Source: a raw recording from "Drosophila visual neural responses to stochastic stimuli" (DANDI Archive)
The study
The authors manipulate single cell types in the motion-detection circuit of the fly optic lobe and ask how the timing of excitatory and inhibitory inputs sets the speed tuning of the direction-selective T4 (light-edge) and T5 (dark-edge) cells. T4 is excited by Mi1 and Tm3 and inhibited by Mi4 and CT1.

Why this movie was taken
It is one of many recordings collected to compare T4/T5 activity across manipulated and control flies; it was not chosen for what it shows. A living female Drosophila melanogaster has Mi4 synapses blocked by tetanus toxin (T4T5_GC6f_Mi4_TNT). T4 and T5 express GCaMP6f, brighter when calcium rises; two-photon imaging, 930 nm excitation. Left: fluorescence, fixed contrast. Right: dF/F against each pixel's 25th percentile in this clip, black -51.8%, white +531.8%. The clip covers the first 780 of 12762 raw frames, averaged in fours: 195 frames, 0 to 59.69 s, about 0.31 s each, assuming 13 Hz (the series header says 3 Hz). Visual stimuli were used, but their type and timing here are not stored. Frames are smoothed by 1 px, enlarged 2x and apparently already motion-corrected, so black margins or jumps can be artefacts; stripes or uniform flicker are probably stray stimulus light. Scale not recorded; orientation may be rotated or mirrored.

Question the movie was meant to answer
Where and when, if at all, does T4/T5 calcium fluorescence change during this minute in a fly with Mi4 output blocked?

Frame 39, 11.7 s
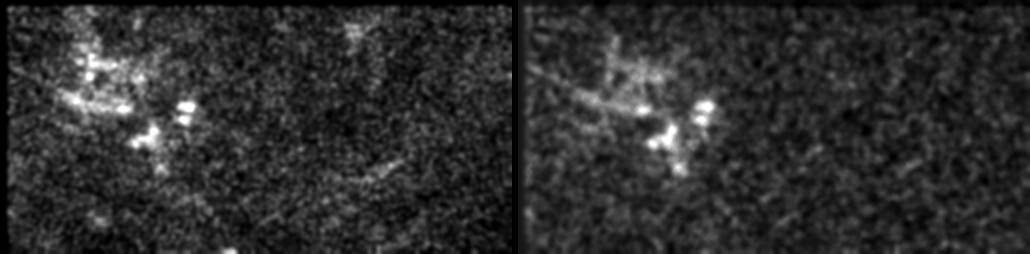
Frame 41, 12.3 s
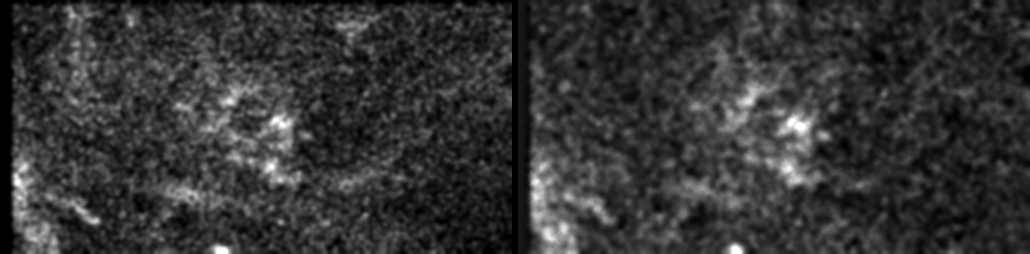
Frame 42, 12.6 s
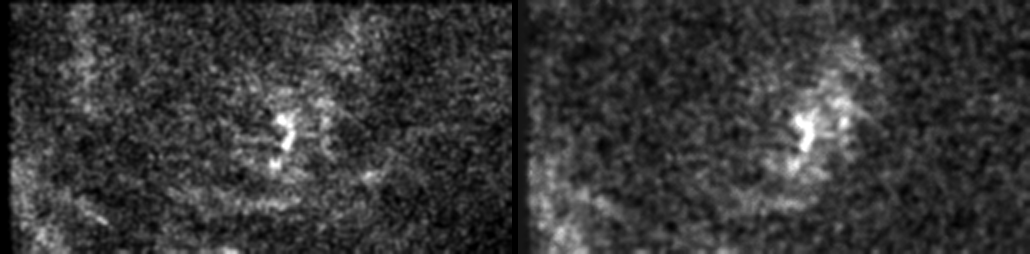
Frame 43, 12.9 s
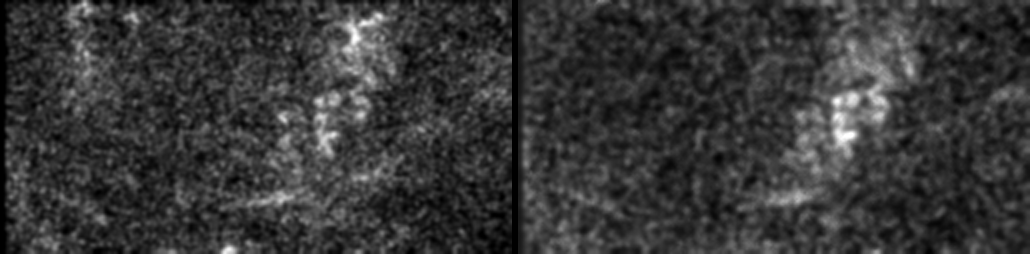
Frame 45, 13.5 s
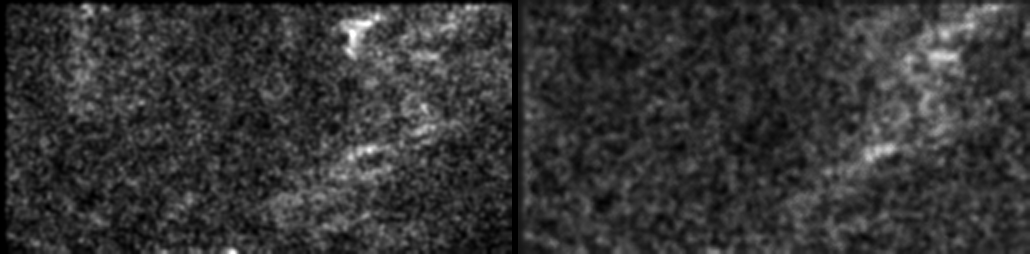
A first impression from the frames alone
The oblique band may be timed as a mirror image around the column's response: before it in the forward light sweep, after it in the reverse one. Seen: the band rises at 8.3 to 10.5 s, before the column's peak near 11.4 s, and again from about 57 s, before the column at 59.7 s. In the reverse third sweep the column peaks at 35.7 s, and the band is faintly visible in fluorescence then. At 36.6 to 37.8 s a short process is raised at the band's upper end. The notes put that process down to focus, but it lies on the band's line and comes about 1 to 2 s after the column, close to the mirror of its lead in the forward sweep. The column itself peaks about every 12 s (11.4, 23.7, 35.7, 47.4, 59.7 s) even though direction reverses. Inference: if edges start at a fixed interval, an equal column interval in both directions puts its receptive field near the middle of the edge path. The band would then view the half of the screen that the edge crosses before the column in forward sweeps and after it in reverse sweeps. That would explain the apparent early response without a separate signal or a stimulus restart cue. The margin shifts at 37.2 s, so focus remains a rival.

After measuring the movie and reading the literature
Early band leads the column in both directions
In one fly's visual system a slanting band of nerve fibres lights up before a neighbouring column in all three apparent bright-edge sweeps, including the one that seems to run backwards, so the proposed before-then-after mirror order is not what the recording shows.

The deciding test came out against the claim. The reader said that the mirror idea fails if the band leads the column whatever the direction. In the one reverse bright sweep, the pixels of the early band rise at about 33.2-33.5 s, some 2.3 s before the column at 35.7 s, at one third to 60% of the forward strength. With the two forward sweeps, the band leads in 3 of 3 bright sweeps. The needed stimulus alignment and repeats could not be run.

What is seen. The column peaks about every 12 s. The band is early in 2 of 2 forward bright sweeps, and a mask from either finds the other. It is quiet at the equivalent early dark times. That these are bright and dark edges is inferred from the background stepping up and down.

The geometry has some support. For blocks peaking between 11.4 and 14.5 s, forward and reverse bright-sweep times add up to 47.1 s with little scatter. Three of four flies with enough blocks show this order; the fourth, a Mi4-blocked fly, shows the opposite sign. The band at 8.3-10.5 s lies outside the fitted range. Its predicted late response at about 36.6-38.8 s is weak, z 1.5-2.7, and a rise with the column (z 3.8) is no smaller. The process taken as the late limb uses other pixels and is silent in early forward windows.

In that fourth fly, early pixels answer almost equally early in both directions and not at the mirror time. The other three testable flies do not show an early reverse rise. The count is therefore 2 of 5 flies, both Mi4-blocked; with no usable control this says nothing about Mi4.

Cause is untested. A response to the early phase of the bright stimulus fits best. Overlapping direction-selective neurites sharing these pixels are a strong rival, because forward and reverse maps agree only weakly in the main movie (r 0.19).

Processing. The clip is an excerpt of 780 of 12762 frames, so there is one reverse bright sweep. Averaging four frames (0.31 s) and 1 px smoothing cannot make leads of 1-3 s, but smoothing, my high-pass and a single optical plane can merge neighbouring neurites. Registration could contribute: margin shifts fall at 9.8 and 58.5 s, although quiet frames show no link.

The nearest paper opened is PMC8769539, which links T4/T5 position, direction and polarity. The source paper could not be opened. Nothing new is established; what is left is an early bright-sweep response of unknown cause.

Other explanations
(a) Overlapping neurites: the 33 s event is the ordinary mirror partner of the activity at about 13.9 s (47.1 - 33.2), from direction-selective neighbours sharing pixels, while the early forward cells stay silent in reverse. For: map r only 0.19, general mirror order, band also active at 13-14 and 25.5 s. Against: the rise survives removal of late-forward pixels (z 6.2). About 30%. (b) The reader's mirror in the same cells. For: weak late rise, z 1.5-2.7. Against: early reverse rise, small late amplitude (about 10-25% of forward), absent in rec_15982286. About 8%. (c) Upper-end process as the late limb. Against: disjoint pixels, silent in early forward windows, bright at 17-19 s. About 3%. (d) Focus or motion for the band: margin shifts at 9.8 and 58.5 s coincide, but quiet-frame correlation is nil and most shifts lack the band. About 7%.

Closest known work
Nearest: PMC8769539 (opened at passages): GCaMP6f in T4/T5 terminals, ON and OFF edges in eight directions, receptive fields linked to anatomical position. Same: position sets when a cell responds. Different: intact flies, lobula plate terminals, known stimuli; the passages read do not describe a band leading a column in both directions. PMC13211874 (opened at passages): T4/T5 terminals separated by direction and polarity, C2/C3 silenced. PMC5582866 (opened at passages): preferred-direction enhancement and null-direction suppression. PMC12488493 (search result only). Left as new: nothing established; an early light-sweep response of unknown cause.

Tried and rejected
My first explanation, that the band is silent in reverse because it is direction-selective, is withdrawn: it was tested only late in the reverse sweep, and the fixed-lead test contradicts it in 2 flies. Hand-drawn traces mix neurites and stray light, so masks were used. Margin as cause of the band: no correlation. Positive control: pixels active at 13.2 s return at 33.8 s, ratio 0.87, z 17; ratios 0.04-0.32 for forward times 11.4-12.6 s, 0.44-0.87 for 13.2-14.4 s. Dark-sweep mirror test: too few blocks. Whole-frame maps in other movies: weak and edge-contaminated. Not possible: stimulus alignment, all 12762 frames, usable control.

